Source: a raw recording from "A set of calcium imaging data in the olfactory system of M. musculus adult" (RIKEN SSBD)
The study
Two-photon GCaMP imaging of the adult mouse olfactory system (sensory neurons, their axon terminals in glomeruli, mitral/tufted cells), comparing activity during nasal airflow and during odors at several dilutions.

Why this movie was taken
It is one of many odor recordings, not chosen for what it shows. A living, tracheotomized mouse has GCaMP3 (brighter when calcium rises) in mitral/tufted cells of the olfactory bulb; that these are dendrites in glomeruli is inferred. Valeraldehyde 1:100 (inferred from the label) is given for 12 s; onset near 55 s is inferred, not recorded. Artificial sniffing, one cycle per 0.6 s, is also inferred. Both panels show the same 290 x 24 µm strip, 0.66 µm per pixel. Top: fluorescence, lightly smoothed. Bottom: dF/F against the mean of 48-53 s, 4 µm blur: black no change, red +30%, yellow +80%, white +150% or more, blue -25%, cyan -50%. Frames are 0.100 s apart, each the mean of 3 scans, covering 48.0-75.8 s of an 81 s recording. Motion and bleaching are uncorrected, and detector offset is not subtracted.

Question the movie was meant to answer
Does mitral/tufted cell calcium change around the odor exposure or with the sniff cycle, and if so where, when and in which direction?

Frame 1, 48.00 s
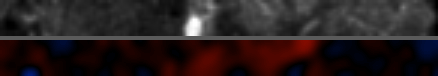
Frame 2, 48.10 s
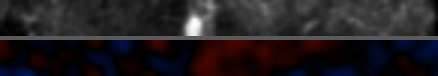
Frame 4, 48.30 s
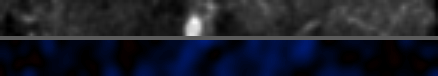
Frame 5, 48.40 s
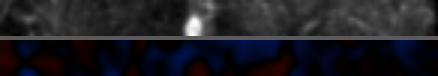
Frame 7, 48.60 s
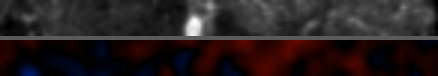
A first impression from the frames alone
The neuropil with the clearest airflow rhythm is the one odor silences, and it is released abruptly at odor end. Seen: before odor this neuropil rises and falls about every 0.6 s. From about 55.5 s it stays below baseline, up to 20-25% at its deepest, and its swing shrinks to less than half. Between 67.5 and 67.8 s it goes from about 10% below to 10% above baseline and the rhythm returns. The suppression holds while the far end fades, and it lifts while the first-responding end is still raised by 25-30%, so it does not scale with either neighbor's calcium. Established: in other work, suppressed mitral/tufted outputs often receive less glutamate from their own axons. Inference: odor may remove an airflow (perhaps mechanosensory) drive from these sensory axons, or inhibition may clamp the tufts. The sharp release fits loss and return of a drive at least as well as slowly decaying inhibition.

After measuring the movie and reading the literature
Odor silences an airflow-following glomerulus, then releases it
In four of four recordings of one spot in a mouse's smell center, a patch of nerve-cell branches that rises and falls with each sniff of clean air sank below its resting level during an odor that excited its neighbors, and recovered within about one sniff of the odor's apparent end.

What is missing comes first. No blank valve trial, airflow trace, calcium-insensitive channel, sensory-axon signal, other odor or other dose was available. The cause is untested, and all counts are four trials of one territory.

The strip crosses three territories of mitral/tufted neuropil. In clean air the middle one follows the sniff at about 1.67 Hz, with amplitude 0.10-0.14 dF/F against 0.03 or less at either end (4 of 4). Valeraldehyde excites both ends and does the opposite in the middle. The first odor cycle loses its upstroke in 4 of 4 trials, and mean calcium sinks to 12-24% below baseline. In two trials that is no lower than the usual troughs. Rhythm falls to 42, 48, 56 and 33%, so below half in 3 of 4.

Release is sharper than the fall. The upward step exceeds every non-odor step in 4 of 4 trials, while the downward step does so in 1 of 4. Rhythm is back by the cycle after the left end's last odor peak in 4 of 4, and earlier in trial 30. Odor end is inferred from that peak. The level then overshoots every comparable pre-odor mean in 4 of 4, by 7-23%.

In-plane motion does not explain the fall, nor do frame averaging or baseline choice, which treat all epochs alike. Axial shift and altered airflow remain possible but unlikely.

The simplest reading is that odor removes or overrides airflow drive to a glomerulus it does not excite. Rhythm and suppression occupy the same territory (partial r -0.60 to -0.75). Inside its core, however, more rhythm does not predict more suppression (partial r near zero in 3 of 4), so no graded rule is claimed. A dim rhythmic band nearer the left end rises during odor, perhaps through mixed light.

Where the drive is lost is open. The first reader's sharp-release argument does not separate loss of input from inhibition renewed at every sniff. The no-scaling argument survives only as absence of evidence: after removing slow trends, cycle-by-cycle coupling to neighbors is weak and of mixed sign, and neighbor calcium may outlast firing. Mechanosensory origin is assumed.

Odor-suppressed mitral/tufted glomeruli are well known. The nearest paper I opened, PMC8059884, found that suppressed tuft calcium was very rarely paired with excitatory glutamate input. What is left here is a repeatable case, in one glomerulus, where suppression falls on the clean-air rhythm and ends with rebound. The likely source paper could not be read and may plot these traces.

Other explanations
1) Bulbar lateral inhibition from excited neighbors (about 0.45 overall). For: simultaneous onset; suppression relaxes over the odor in 3 of 4 trials as neighbors adapt; overshoot. Against: no relaxation in 27 (-0.190 to -0.189 while right falls 0.312 to 0.084), and once the shared slow trend is removed, cycle-by-cycle coupling of mid to left (0.10, -0.17, -0.09, 0.23) or right (0.17, 0.01, 0.33, 0.16) is absent or of the wrong sign in most (16 cycles each). Neighbor calcium is a poor proxy for inhibition, so this does not exclude it. The sharp release does not discriminate: inhibition renewed each sniff would also end within a sniff. The lingering left signal (fit tau 1.4-2.4 s) may outlast firing.
2) Odor switching lowers nasal airflow (about 0.07). A blank is needed and absent. Against: the left end keeps cycling at the same frequency, but its cycling is then odor-driven, so this is only partial evidence.
3) Motion or axial focus (about 0.03). Against: in-plane regression and matched-shift frames (-0.001, 0.028, 0.033, 0.004), repeats, opposite-signed neighbors. Axial shift cannot be measured in one plane; the bright structure dims (-0.10 to -0.19 after odor).
4) Bleaching, blood flow, processing (about 0.02). Against: rapid reversal with overshoot.
5) The rhythm may come from ambient odorant or circuit entrainment rather than mechanosensation: untested.

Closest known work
Nearest: PMC8059884 (opened). Same: odor-suppressed tuft calcium in glomeruli, usually with suppressed glutamate. Left as new: in one glomerular territory, 4 of 4 trials, suppression falls on the clean-air sniff rhythm, with return and overshoot at odor end; no such link found in the passages I read.
PMC11908152 (opened): suppression in some mitral/tufted glomeruli grows with excitation in others. Differs: awake; no sniff-rhythm link in passages read.
PMC6597857 (opened): cites about a third of mitral/tufted cells suppressed by odor; 9.5% of superficial tufted cells respond to clean air. Differs: single cells.
PMC13116878 (opened): cites airflow responses in about 50% of glomeruli in sensory axons and 80% in mitral dendrites; basal activity permits graded decreases.
PMC7378796 (opened): sniff-locking of inputs and outputs.
PMC7335155 (opened): sensory-neuron antagonism and inhibitory responses; cites Inagaki et al. (not opened).
PMC3610170 (opened): respiration-modulated mitral/tufted calcium.
PMC6367436 (abstract only): sparse lateral inhibition.

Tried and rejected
Withdrawn: that pixels with more rhythm are more suppressed as a graded rule (core partial r near zero in 3 of 4, -0.37 in 26). Withdrawn: that relaxation of suppression favors neighbor inhibition (no coupling after removing slow trend). Narrowed: onset is abrupt for the rhythm but gradual for the mean (step beyond null in 1 of 4). Tau fits of the fall (0.36-0.65 s) do not separate mechanisms. The bright structure's dimming was set aside as motion- or focus-prone.
Could handling produce it? Three-scan averaging gives six samples per sniff: it can shrink the swing and blurs timing by about 0.1 s, but equally before and during odor. The 4-um blur affects only the color panel; I used the gray one (lightly smoothed, projected to 8 bits). Baseline choice cannot create a within-trial fall and overshoot. Unsubtracted offset and scattered light scale percentages; rising neighbor light would hide a fall, not make one. The excerpt (48-75.8 of 81 s) leaves only 7 s of baseline, and late motion in 27 (about 73-75 s) widens its null.

